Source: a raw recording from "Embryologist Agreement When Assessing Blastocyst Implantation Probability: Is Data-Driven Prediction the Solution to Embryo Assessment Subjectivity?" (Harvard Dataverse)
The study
The authors compare how embryologists, and a data-driven model, judge the implantation probability of human IVF embryos from time-lapse videos. Three embryologists also gave Gardner scores. There are no treatment or control groups.

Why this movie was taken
It is one recording of many, collected as material for grading and not chosen for a particular event; it may be uneventful. It shows one living human embryo in a round culture microwell of a time-lapse incubator (EmbryoScope-type, inferred). Grey is label-free transmitted light at a single focal plane; the large ring is the wall of the well. There are 473 frames, about 15.0 min apart (slightly uneven), from 1.0 h to 119.1 h on the instrument's clock (frame 100 = 25.8 h, 200 = 50.8 h, 300 = 75.8 h, 400 = 100.8 h). Clock zero is inferred to be insemination. No stimulus or treatment is recorded; insemination method, culture conditions, pixel size, grade and outcome are not given. Made from compressed video, shrunk to 360 px, labels blanked, no registration; abrupt whole-field changes of position, focus or brightness are probably from the instrument or dish handling. One plane hides what lies out of focus.

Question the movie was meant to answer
How does this embryo's appearance change over the recording, what events can be seen, and when?

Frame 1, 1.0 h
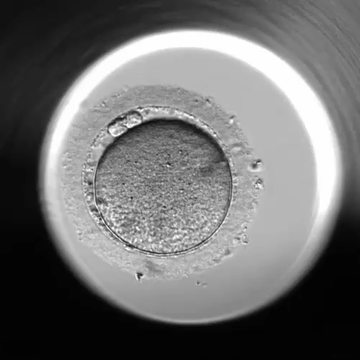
A human egg at the very start of development sits inside its zona pellucida, the thick glycoprotein coat that binds sperm and later holds the dividing cells together. Between coat and egg lies the fluid-filled perivitelline space, widest beside the polar body, the small cell that discards surplus chromosomes. In human eggs generally, sperm entry triggers calcium oscillations that release cortical granules and complete meiosis II. A second polar body is extruded, two pronuclei form, and cleavage divides the cytoplasm without growth, running on maternal stores until the embryonic genome takes over around the four- to eight-cell stage. Compaction and a blastocyst would normally follow by day five. The recording asks how far, and on what schedule, this embryo follows that path.

At 1.0 h the egg is a single, smooth-edged round cell with no pronuclei visible, as expected so early. Two joined lobes lie in the perivitelline space: probably a first polar body that has split, since the second usually appears a few hours after sperm entry, though one plane cannot exclude both being present. The cytoplasm is coarser away from them, suggesting uneven organelle distribution. The cumulus cells are gone, compatible with preparation for ICSI, and fertilization itself is not yet demonstrated.

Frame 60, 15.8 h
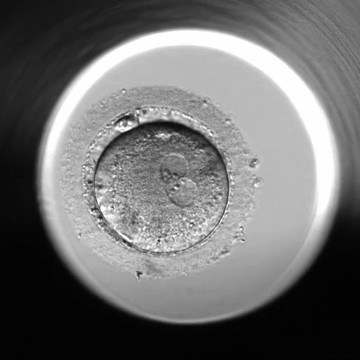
The egg has become a two-pronucleate zygote, good evidence of normal fertilization. No pronuclei are visible at 6.0 h. One is faint by 7.3 h, two by 8.3 h, and both are sharply outlined, side by side, by 10.8 h, each presumably a nuclear envelope rebuilt around one parental genome; which is maternal cannot be told here. They lie off-centre and remain intact at 15.8 h, probably while replicating DNA.

Nucleolar precursor bodies collect where the pronuclei face each other, evident from 10.8 h. In human and bovine zygotes, dynein and microtubules draw them and the chromatin toward the centrosomes at this interface, helping the first spindle gather both genomes. The cytoplasm also reorganizes, with pale patches at the cortex and finer texture centrally, probably through microtubule-based organelle transport.

The egg probably completes meiosis II at about 2.5 to 2.8 h, when a pale patch appears at its surface some way from the first polar body and then stays there. It could be the second polar body lying out of focus, although the extrusion itself is not resolved. The original polar body lobes change shape and look more compact by 15.8 h, perhaps degenerating or turning.

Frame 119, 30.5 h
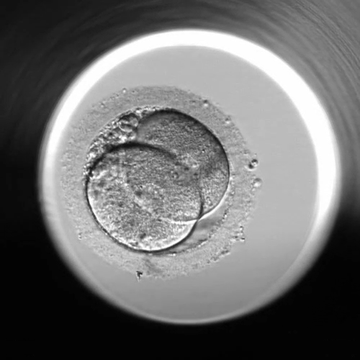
The zygote has completed its first mitosis, producing two blastomeres of similar visible size. The pronuclei are intact at 22.0 h, with their nucleolar precursor bodies still gathered at the interface, and gone by 22.5 h. Envelope breakdown lets spindle microtubules reach both parental chromosome sets. The cytoplasm becomes more uniform in the same half hour, probably as mitotic reorganization of the cytoskeleton redistributes organelles. At 24.5 h the cell has elongated and flattened on two opposite sides, the start of furrowing, and by 24.8 h it is two cells, a division driven in animal cells by an actomyosin ring. Breakdown to cleavage takes about 2.4 h, close to the 2.6 to 3.1 h means reported for human ICSI zygotes [PMC11989818].

The pale surface patch turns into a distinct small round body in the new cleft at 24.8 h, in the same place, so it is probably the second polar body; it then slides toward the first. A cluster of small bodies forms later, beside the nearer blastomere at 26.5 to 27.0 h, about two hours after cleavage, and persists at 30.5 h. They are probably cytoplasmic fragments shed by an unsettled cortex, though movement into focus could contribute. The blastomeres shift but do not divide again, consistent with a long second cell cycle.

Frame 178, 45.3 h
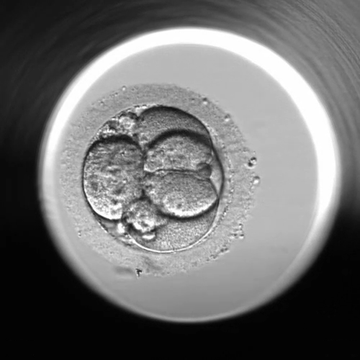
The embryo has gone through its second round of cleavage, passing from two cells to at least four within about half an hour. At 35.5 h the nearer blastomere has elongated and flattened, and by 35.8 h furrows on both sides have cut it in two. The other blastomere is already creased at 36.0 h, and by 36.3 h its outline too has given way to separate upper and lower cells. The two-cell stage therefore lasted about 11 h, as is typical, and the two sisters divided almost together. Over the next two hours the daughters slide past one another into a new packing. Three cells then lie in focus. The out-of-focus curves above and below them could belong to one cell or two, so a fifth cell, and with it an irregular division, cannot be excluded.

The divisions also coincide with new fragmentation: granular material appears at the first furrow at 35.8 h and becomes a second cluster of small bodies opposite the first, probably cytoplasm pinched off by an unstable cortex during cytokinesis. A rounded body between the cells at 38.0 h is no longer distinct by 38.8 h, perhaps displaced or reabsorbed.

No further division is evident through 45.3 h. Two blastomeres press together along a straightening border, local contact rather than compaction.

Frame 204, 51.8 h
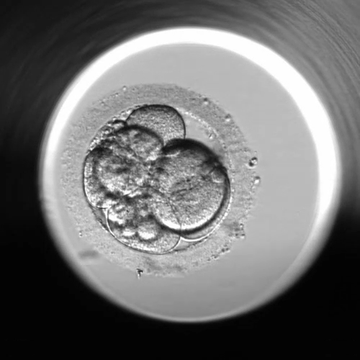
The embryo has resumed dividing, beginning the third round of cleavage about eleven hours after the four-cell stage was reached. The first to change is the out-of-focus cell beneath the others: between 47.3 and 47.8 h its broad rim pinches inward, leaving a narrower cell and a separate curve beside it, so it has probably divided. The coarse-textured blastomere beside the original polar body cluster follows. It is intact at 48.0 h, its outline has broken up by 48.3 h, and by 49.5 to 50.8 h several smaller profiles occupy that area, though overlapping fragments prevent an exact count. Between 51.3 and 51.6 h the upper cell beneath the zona abruptly shrinks to a narrower, rounder profile and opens perivitelline space, which may be a third division or a displacement. At least six cells, probably seven, seem likely at 51.8 h, on a typical human schedule.

The paired blastomeres behave differently. Their shared border fades into one rounded outline at 47.5 h, an oblique boundary is clear again by 49.5 to 50.8 h, and a single outline with a faint internal line returns at 51.6 to 51.8 h. Reversible adhesion or overlap could explain this; membrane fusion (reverse cleavage) is possible but unproven. The intervening separation argues against sustained compaction. Fragments persist, some now overlying the lower cell.

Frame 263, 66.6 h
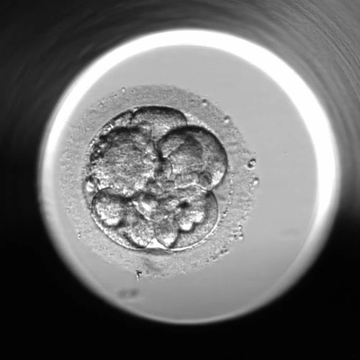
The embryo spends most of this interval between divisions, then changes abruptly. From 54.3 to 65.1 h its main blastomeres largely keep their places, probably in a long interphase of DNA replication while control passes from maternal stores to the embryonic genome, which is known from other work to activate around this stage.

The paired blastomeres stay distinct throughout, with a clear peripheral cleft, so any fusion at 51.8 h was not lasting; overlap fits better, though fusion followed by re-division remains possible. The coarse-textured cell opposite them gains a larger, clearer outline by 61.6 to 64.1 h, through spreading, movement into focus or perhaps fragment reabsorption.

Division probably resumes with the lower cell that carries the fragments. It is smooth and round at 65.3 h, distorted with a gap opening beneath the zona at 65.6 h, and split into lobes by 65.8 h. Between 66.3 and 66.6 h the lower paired cell also loses its large outline and several smaller profiles fill that half, while its partner rounds up. Shifting cells and fragments prevent a count. Deep clefts remain, so the embryo has not compacted.

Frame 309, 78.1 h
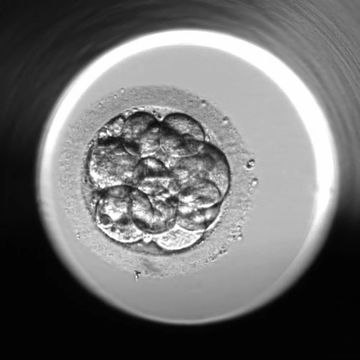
The embryo is cleaving asynchronously into many smaller cells, without growth, having probably entered its fourth round. By 68.1 to 68.6 h the profiles that broke up the lower half have resolved into rounded cells. The coarse blastomere next to the polar body cluster keeps its even outline until 68.3 h and has lost it by 68.6 h; smaller profiles replace it, so it has probably divided too. A small round body becomes distinct at the centre, beside it, by 69.3 to 69.6 h and persists; it could be a small daughter cell or a large fragment. Beneath the zona, the single broad cap, intact at 71.8 h, gives way to two rounded cells with a notch between them by 72.8 h. A change this fast, into two lasting cells, is very probably a division.

The upper member of the former pair remains the largest outline, probably lagging. Ten or more cells seem likely, although fragments and overlap prevent a count.

Cells still bulge separately at 78.1 h, so E-cadherin adhesion and cortical actomyosin tension, which drive compaction in mammalian embryos, have not yet visibly flattened them together. Fragments remain outside the cells near the polar body.

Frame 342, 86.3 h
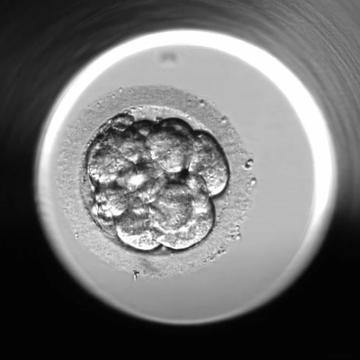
The embryo shows the first signs of compaction, but they are partial and division probably continues. From 80.8 to 82.1 h several sharp borders between inner cells soften. By 85.1 h the two caps beneath the zona are shallower, with more perivitelline space above them, as if the cells were being drawn inward. In mouse and human embryos, rising cortical actomyosin tension at the outer surface pulls cells together while E-cadherin holds their contacts. Overlap and cells moving through focus could also blur borders.

The large lagging blastomere keeps its broad bulge until 83.6 h, then narrows. By 86.3 h only a smaller cell bulges there, with other rounded profiles beside it, so it has probably divided. A deep notch and a dark gap now separate it from the cells below, perhaps because cells round up and loosen contacts at mitosis. Small bodies persist at the margin beside the polar body region, apparently left outside the adhering mass.

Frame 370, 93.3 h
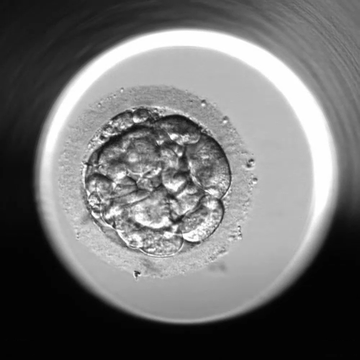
The embryo compacts over part of its surface, then begins to open spaces between its cells. By 87.6 h the deep notch and dark gap beside the lagging blastomere's daughters have closed, and by 88.6 to 89.8 h that flank is one smooth contour with blurred inner borders. This fast closure fits cells re-adhering after mitosis as actomyosin tension and E-cadherin contacts draw them together. The opposite flank stays lobed, so compaction is incomplete. A round cell stands out at 89.8 h, perhaps in mitosis, and fades over the next half hour; a second stands out nearer the smooth flank at 90.6 to 90.8 h.

At 91.1 h a sharp-edged cleft appears between that second round cell and the outer layer. By 93.3 h the outer cell there is bounded by a thin curved inner edge, inner borders are crisp, and a neighbouring cell bulges again after pulling away from the zona at 92.3 to 92.8 h. This could be early fluid accumulation, driven in mammalian embryos by ion transport and sealed by tight junctions, or simply loosened contacts; no definite blastocoel is visible. Fragments beside the polar body region now form a crescent against the zona, excluded from the embryo.

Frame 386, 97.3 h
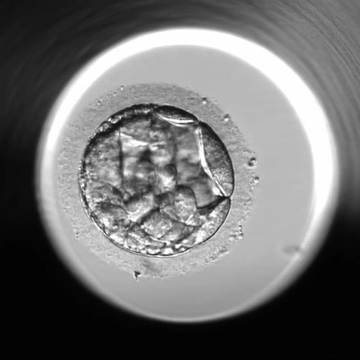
The embryo is cavitating: its outer cells are pumping and sealing in fluid, turning the morula into an early blastocyst, at a typical time for human embryos. A pocket opens by 94.1 to 94.6 h where two outer cells meet on the smooth flank. By 95.3 h it is a clear space, and by 96.6 h it runs behind both that cell and the cap beneath the zona. This supports the earlier cleft there as early fluid accumulation. A second angular space appears deeper at 96.1 to 96.6 h. By 97.3 h the clear area spans much of the upper half, crossed by out-of-focus cells, so the spaces may be joining. In mouse, pressurized fluid splits cell contacts and small lumens merge into one.

The bordering cells thin into plates, probably early trophectoderm. Rounded cells gather opposite, perhaps including future inner cell mass, though one plane cannot assign fate. Swelling fills the perivitelline space, smooths the lobed flank and squeezes the fragment crescent into a thin rim. The zona is not clearly thinner yet.

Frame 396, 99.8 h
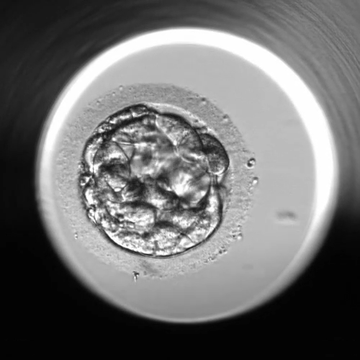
The young blastocyst expands its cavity, then abruptly deflates in part. From 97.8 to 99.3 h fluid spreads behind the outer cells, the lower pocket rounds into a smooth dome, and the embryo presses against the zona. Cells opposite crowd together, as expected if ion and water transport keep raising pressure behind sealed trophectoderm junctions.

The embryo is still full-sized at 99.6 h, so the seal probably fails within the next quarter hour. By 99.8 h it has lost about 6% of its diameter, roughly a sixth of its volume if spherical. Perivitelline space reopens, stretched outer cells recoil into rounded bulges, and fragments reappear along the opposite margin. Clear areas remain, so much of the fluid is retained; a loss under half the volume is classed elsewhere as a contraction, not a full collapse [PMC6993169]. The speed fits leakage followed by actomyosin-driven contraction, rather than slowed pumping.

The large outer plate may be where it began. It thickens at 99.3 h, rounds into a tall dome crossed by a straight line at 99.6 h, before any shrinkage, and by 99.8 h a small round cell protrudes there, beside a pinched gap. In mouse, mitotic rounding of trophectoderm can break junctions and release fluid. The order of events fits that here, but neither a spindle nor a leak is visible.

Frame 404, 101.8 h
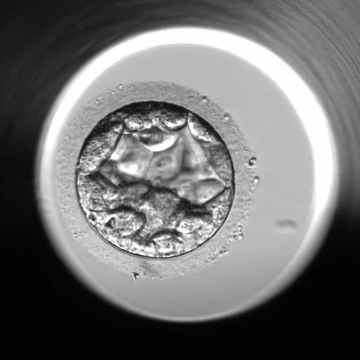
The blastocyst reseals and re-expands, so the collapse was brief. By 100.1 h the protruding cell on the leaking flank is already flattening into a thin plate, and by 100.6 h it lies against the zona over a straight-edged cavity. Perivitelline space closes almost all round by 101.6 h, which shows real swelling rather than a focus change. The fast recovery suggests that junctions re-formed quickly and some fluid was retained. In mammalian trophectoderm, Na⁺/K⁺-ATPase drives ion transport, and water follows.

A smaller pocket on the opposite flank stays separated by cells until 101.1 h, when a rounded cell or cluster hangs from the roof. By 101.6 h that partition has gone and one cavity spans the embryo, probably by pocket merging. Its angular corners sit where neighbouring cells meet, as expected of a wall under tension.

Several rounded cells still bulge from the roof at 101.8 h. The half opposite the cavity remains loosely packed, with no distinct inner cell mass yet.

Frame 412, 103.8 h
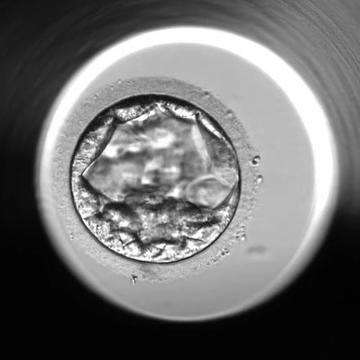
The blastocyst now expands against its coat, so the reseal after collapse is holding. The embryo's diameter grows steadily by about 8%, roughly a quarter more volume if it is spherical. The zona is stretched outward with it and may be slightly thinner. Continued ion pumping with water following, behind tight junctions, would supply that pressure.

The wall cells take up the stretch. The rounded cells bulging from the roof flatten by 102.6 h, and by 103.8 h they are thin facets meeting at angular junctions, increasingly like a trophectoderm epithelium.

Opposite the cavity, the spaces around rounded cells close and the mass becomes a shallower, denser layer, through compression and probably adhesion. One cell stands out as a dome on the cavity floor at 102.6 to 102.8 h, then gives way to a broader, lobed profile by 103.1 h. It may have divided, but spreading or overlap fits too. The inner cell mass, if present there, is still not a distinct cluster.

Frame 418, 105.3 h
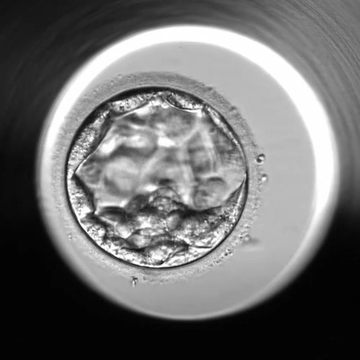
The blastocyst keeps inflating, and its coat is now visibly yielding. The embryo gains about 7% in diameter, roughly another quarter in volume if it is spherical, with no sign of a second collapse. The zona thins by about a sixth, confirming the thinning suspected earlier. Its outer margin moves out less than half as far as the embryo's edge does, as expected if a fixed amount of glycoprotein is stretched over a larger surface. The trophectoderm wall must therefore still be holding fluid under pressure. Pale lines crossing the cavity by 105.3 h are probably out-of-focus borders of wall cells.

Opposite the cavity, a central mound persists from 104.1 h and stands out by 104.8 to 105.3 h as several rounded cells, while the floor on either side dips. It may be an early inner cell mass gathering as the surrounding cells spread, though shifting focus could contribute and fate is unmarked. A separate domed cell on the floor at 104.1 h flattens by 104.6 h, through spreading, division or movement out of focus.

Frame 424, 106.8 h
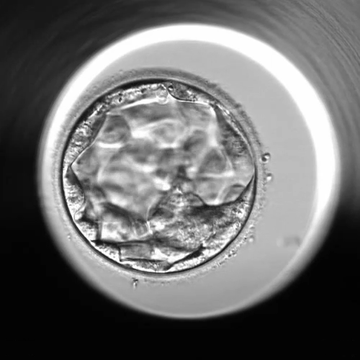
The blastocyst keeps inflating while fluid reshapes the floor of its cavity. The embryo gains another 7% or so in diameter, roughly a fifth in volume if spherical, and the zona thins further, so the trophectoderm seal still holds. More pale lines form a polygonal mesh across the cavity, as expected of trophectoderm cells stretched flat and seen out of focus, though a small shift of the focal plane could help reveal them.

On the floor, the central mound of distinct rounded cells loses its outline by 105.8 h. From 106.1 h a broader granular mass with few visible borders lies to one side. These cells are probably adhering into an early inner cell mass, although overlap could blur borders, so the 105.3 h mound was not yet a settled cluster. On the other side, clear spaces open and become straight-edged by 106.8 h, probably as fluid separates and flattens the floor cells. A small round body there at 106.3 to 106.6 h is no longer distinct by 106.8 h; it could be a fragment or a bleb.

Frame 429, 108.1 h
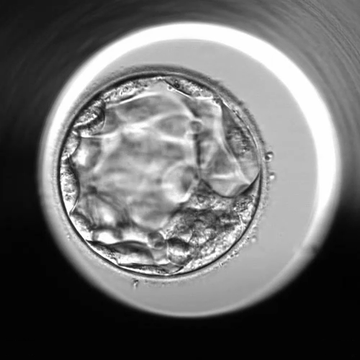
The blastocyst keeps expanding, more modestly, while its wall cells change shape and its inner cells gather. It gains about 4% in diameter, roughly an eighth in volume if spherical. On the flank away from the inner mass, flat trophectoderm facets thicken from 107.3 h and become domes by 107.8 to 108.1 h. This local rounding under continued inflation suggests cells entering mitosis, and a cleft-like line in one dome at 108.1 h may be division. Unlike at 99.8 h, no shrinkage follows, so the junctions probably hold.

The granular mass to one side of the floor gains a curved edge and crowded, rounded cell outlines, strengthening its reading as a forming inner cell mass. From its tip a band seen at 107.1 h sharpens into a narrow strand toward the roof, with a small round body on it by 107.8 h. Cytoplasmic strings carrying vesicle-like bodies are known in human blastocysts [PMC10366360], but an in-focus cell border or fold could look similar. The small round body on the floor, indistinct at 106.8 h, is visible again from 107.1 h close to its earlier place, so it had gone out of focus rather than disappeared. A body this lasting is more likely a fragment than a bleb.

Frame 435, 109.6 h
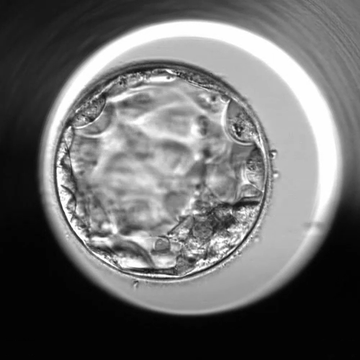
The blastocyst keeps inflating while individual wall cells round up and spread again. It gains about 5% in diameter, roughly 15% in volume if spherical, and perivitelline space stays closed, so the trophectoderm seal holds through these shape changes.

On the flank away from the inner mass, the lower domes flatten into a thin wall by 108.8 to 109.6 h, as expected of cells re-spreading after mitosis. The uppermost dome stays rounded, so the division suspected there remains unproven. Near the inner mass, a long, taut plate holds its straight edge until 109.3 h. By 109.6 h it has given way to two separate bulges with a clear gap between them. This speed fits mitotic rounding and perhaps cytokinesis, but recoil after local detachment could look similar.

The inner mass stays crowded, with its peak lower. The strand becomes less continuous, but small bodies persist along its line, modestly favouring a cytoplasmic string over a fold. The floor body remains, probably a fragment.

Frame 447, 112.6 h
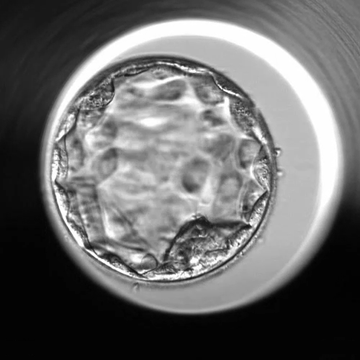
The blastocyst gathers its inner cells into a distinct, compact cluster, and its expansion briefly reverses before resuming. Between 109.8 and 110.1 h it loses about 2% of its diameter, roughly 5% of its volume if spherical. It then stalls until about 111 h and swells again, ending about 4% wider than at 109.6 h. It stays pressed against the zona, so this is a minor contraction or leak that soon stops. It comes half an hour after the wall cell near the inner mass became two bulges, and a loosened junction there is possible but not seen.

The inner mass begins as a ragged, spreading slope. Its cavity-facing edge smooths from 110.6 h, and by 112.1 to 112.6 h it is a steep dome that meets the thin floor at a sharp corner. This is the clearest inner cell mass so far, probably shaped by cell adhesion and contractile tension while neighbouring trophectoderm stretches away. The strand still reaches from the mass toward the roof at 110.1 h, is faint and beaded at 110.4 h and gone by 110.6 h, just after the contraction; a string may have slackened, retracted or broken, or left focus.

The tall cell near the inner mass flattens gradually from about 111.6 h. The wall becomes a scalloped series of shorter segments, compatible with more trophectoderm cells, though no cytokinesis is seen. Ladder-like lines across one flank may be tension folds. The small floor body persists beside the mass.

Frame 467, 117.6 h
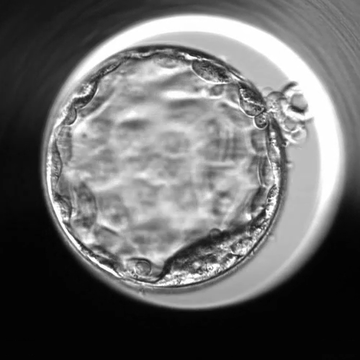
The blastocyst begins pushing material through a narrow breach in its coat, an early step of hatching, and then pulses. At 113.3 h the zona looks intact there; by 113.6 h a smooth, granule-filled sphere sits outside, joined by a smaller one by 114.3 h, and the inner wall cells taper to the same point, consistent with cytoplasm or cells squeezed through a small hole. Pressure and local trophectoderm activity probably both contribute; the hole could be an ICSI puncture or a weak spot. The spheres change shape repeatedly, becoming a multilobed cluster by 117.6 h. They could be blebs, herniating trophectoderm cells or expelled fragments.

The embryo swells until 114.1 h, then shrinks by about 5% in diameter over the next hour. It recovers, drops nearly 4% within the quarter hour before 116.1 h, and swells by 7 to 8% to 117.6 h, ending about 7% wider than at 112.6 h. These losses, roughly 14% and 11% of its volume if spherical, are contractions, not collapses [PMC6993169]. The extruded spheres hold under 1% of that volume, so most of the fluid must have leaked out, perhaps near the breach, with the seal closing again each time.

The inner cell mass lowers from a steep dome from 113.6 h into a broad lens by 115.1 to 117.6 h, probably as its attached wall stretches. The floor body now appears enclosed by a wall cell, perhaps engulfed, though overlap could look alike.

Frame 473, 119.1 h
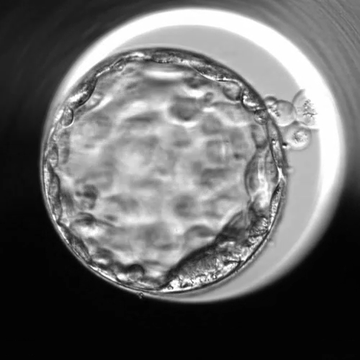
The blastocyst stops growing noticeably, and its wall begins to buckle inward locally without a general collapse. Its diameter wavers by 1 to 2%, dipping slightly between 117.8 and 118.3 h and then recovering, so fluid input and loss are roughly balanced. On the flank between the breach and the inner cell mass, a thin segment of trophectoderm bows into the cavity from 118.3 to 118.6 h, leaving a pale gap beneath the zona by 119.1 h. A local contraction or detachment, perhaps the start of another contraction of the whole embryo, could cause this, but cell rounding is also possible.

Outside the breach, the lobed cluster resolves into separate smooth spheres, at least one granular. They remain beside the hole without steadily growing, which fits extruded cells or blebs better than advancing hatching.

The inner cell mass stays a broad lens, and the small body on its surface fades as neighbouring cells dome up. The recording ends with an expanded blastocyst, its zona thin and breached, and hatching only just begun.

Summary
The embryo divides its cytoplasm without early growth, then builds an epithelium that inflates it. The egg showed two pronuclei by 8.3 h, lost them between 22.0 and 22.5 h, and was two-celled by 24.8 h. It had at least four cells by 36.3 h and probably six or seven by 51.8 h, with fragments shed around the first two cleavages. Later divisions were asynchronous. Partial compaction began at about 80–86 h and was smoothest at about 89 h, probably through cell adhesion and actomyosin tension. Fluid pockets opened from about 94 h and joined into one cavity by 101.6 h, after a brief partial collapse between 99.6 and 99.8 h that cost about a sixth of the volume. Ion pumping with water following, behind resealed trophectoderm junctions, probably drove the later swelling: the embryo ends roughly 1.8 times as wide as the egg. That swelling was interrupted by small contractions at 109.8–110.1, 114.1–115.1 and 115.8–116.1 h, each followed by re-expansion. The inner cell mass gathered into a dome by 112.6 h, then flattened. Material emerged through the zona between 113.3 and 113.6 h, and growth had levelled off by 119.1 h.

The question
The movie answers this clearly for the main stages and only partly for individual divisions. The frames show one smooth cell at 1.0 h, a two-pronucleate zygote at 8.3–22.0 h, two cells at 24.8 h, several cells from 36.3 h, and a fragmented, uncompacted cleavage embryo at 66.6 h. A clear cavity appears at 95.3–97.3 h, the partly collapsed state at 99.8 h, an expanding blastocyst at 106.8 h, and a thin, breached zona at 119.1 h. A body that appears at 2.5–2.8 h and lies in the first cleavage cleft is probably the second polar body, but its extrusion is not resolved. Exact cell counts after two cells, complete compaction and cell fate remain unresolved in one unlabelled plane. Complete hatching and implantation are not shown.

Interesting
1. The zona may thin more than stretching alone explains. From 101.8 to 106.8 h its visible thickness falls by about 40–50%, whereas a shell of constant volume would thin by about a quarter, suggesting gel compression, water loss or enzymatic erosion; pressure and proteases are both held to thin the human zona [PMC12985992]. Confidence is low to moderate because its outer edge blurs as it thins. Calibrated three-dimensional imaging and protease inhibition in donated embryos could test this.

2. Cell rounding precedes fluid loss on some occasions but not others. A wall cell rounds into a dome at 99.6 h, just before the embryo shrinks, and a wall plate becomes two bulges at 109.6 h, half an hour before a 2% dip; the domes at 107.8–108.1 h are followed by steady growth. Mitotic rounding may loosen junctions, less seriously as the wall matures. Confidence is high for the shapes and sizes and low for the cause. Live chromatin and junction markers with a fluid tracer could distinguish mitosis from leakage.

3. Once the zona is breached, the blastocyst pulses: it loses about 14% and then 11% of its volume and re-expands each time, while spheres sit outside the hole. The spheres are far too small to hold the lost fluid and do not steadily enlarge, so they may be blebs, extruded cells or trapped fragments rather than advancing hatching. Confidence is high for the contractions and the emergence, and low for the leak site and the spheres' identity. DNA and membrane staining could identify them; insemination records could help assess an ICSI puncture.

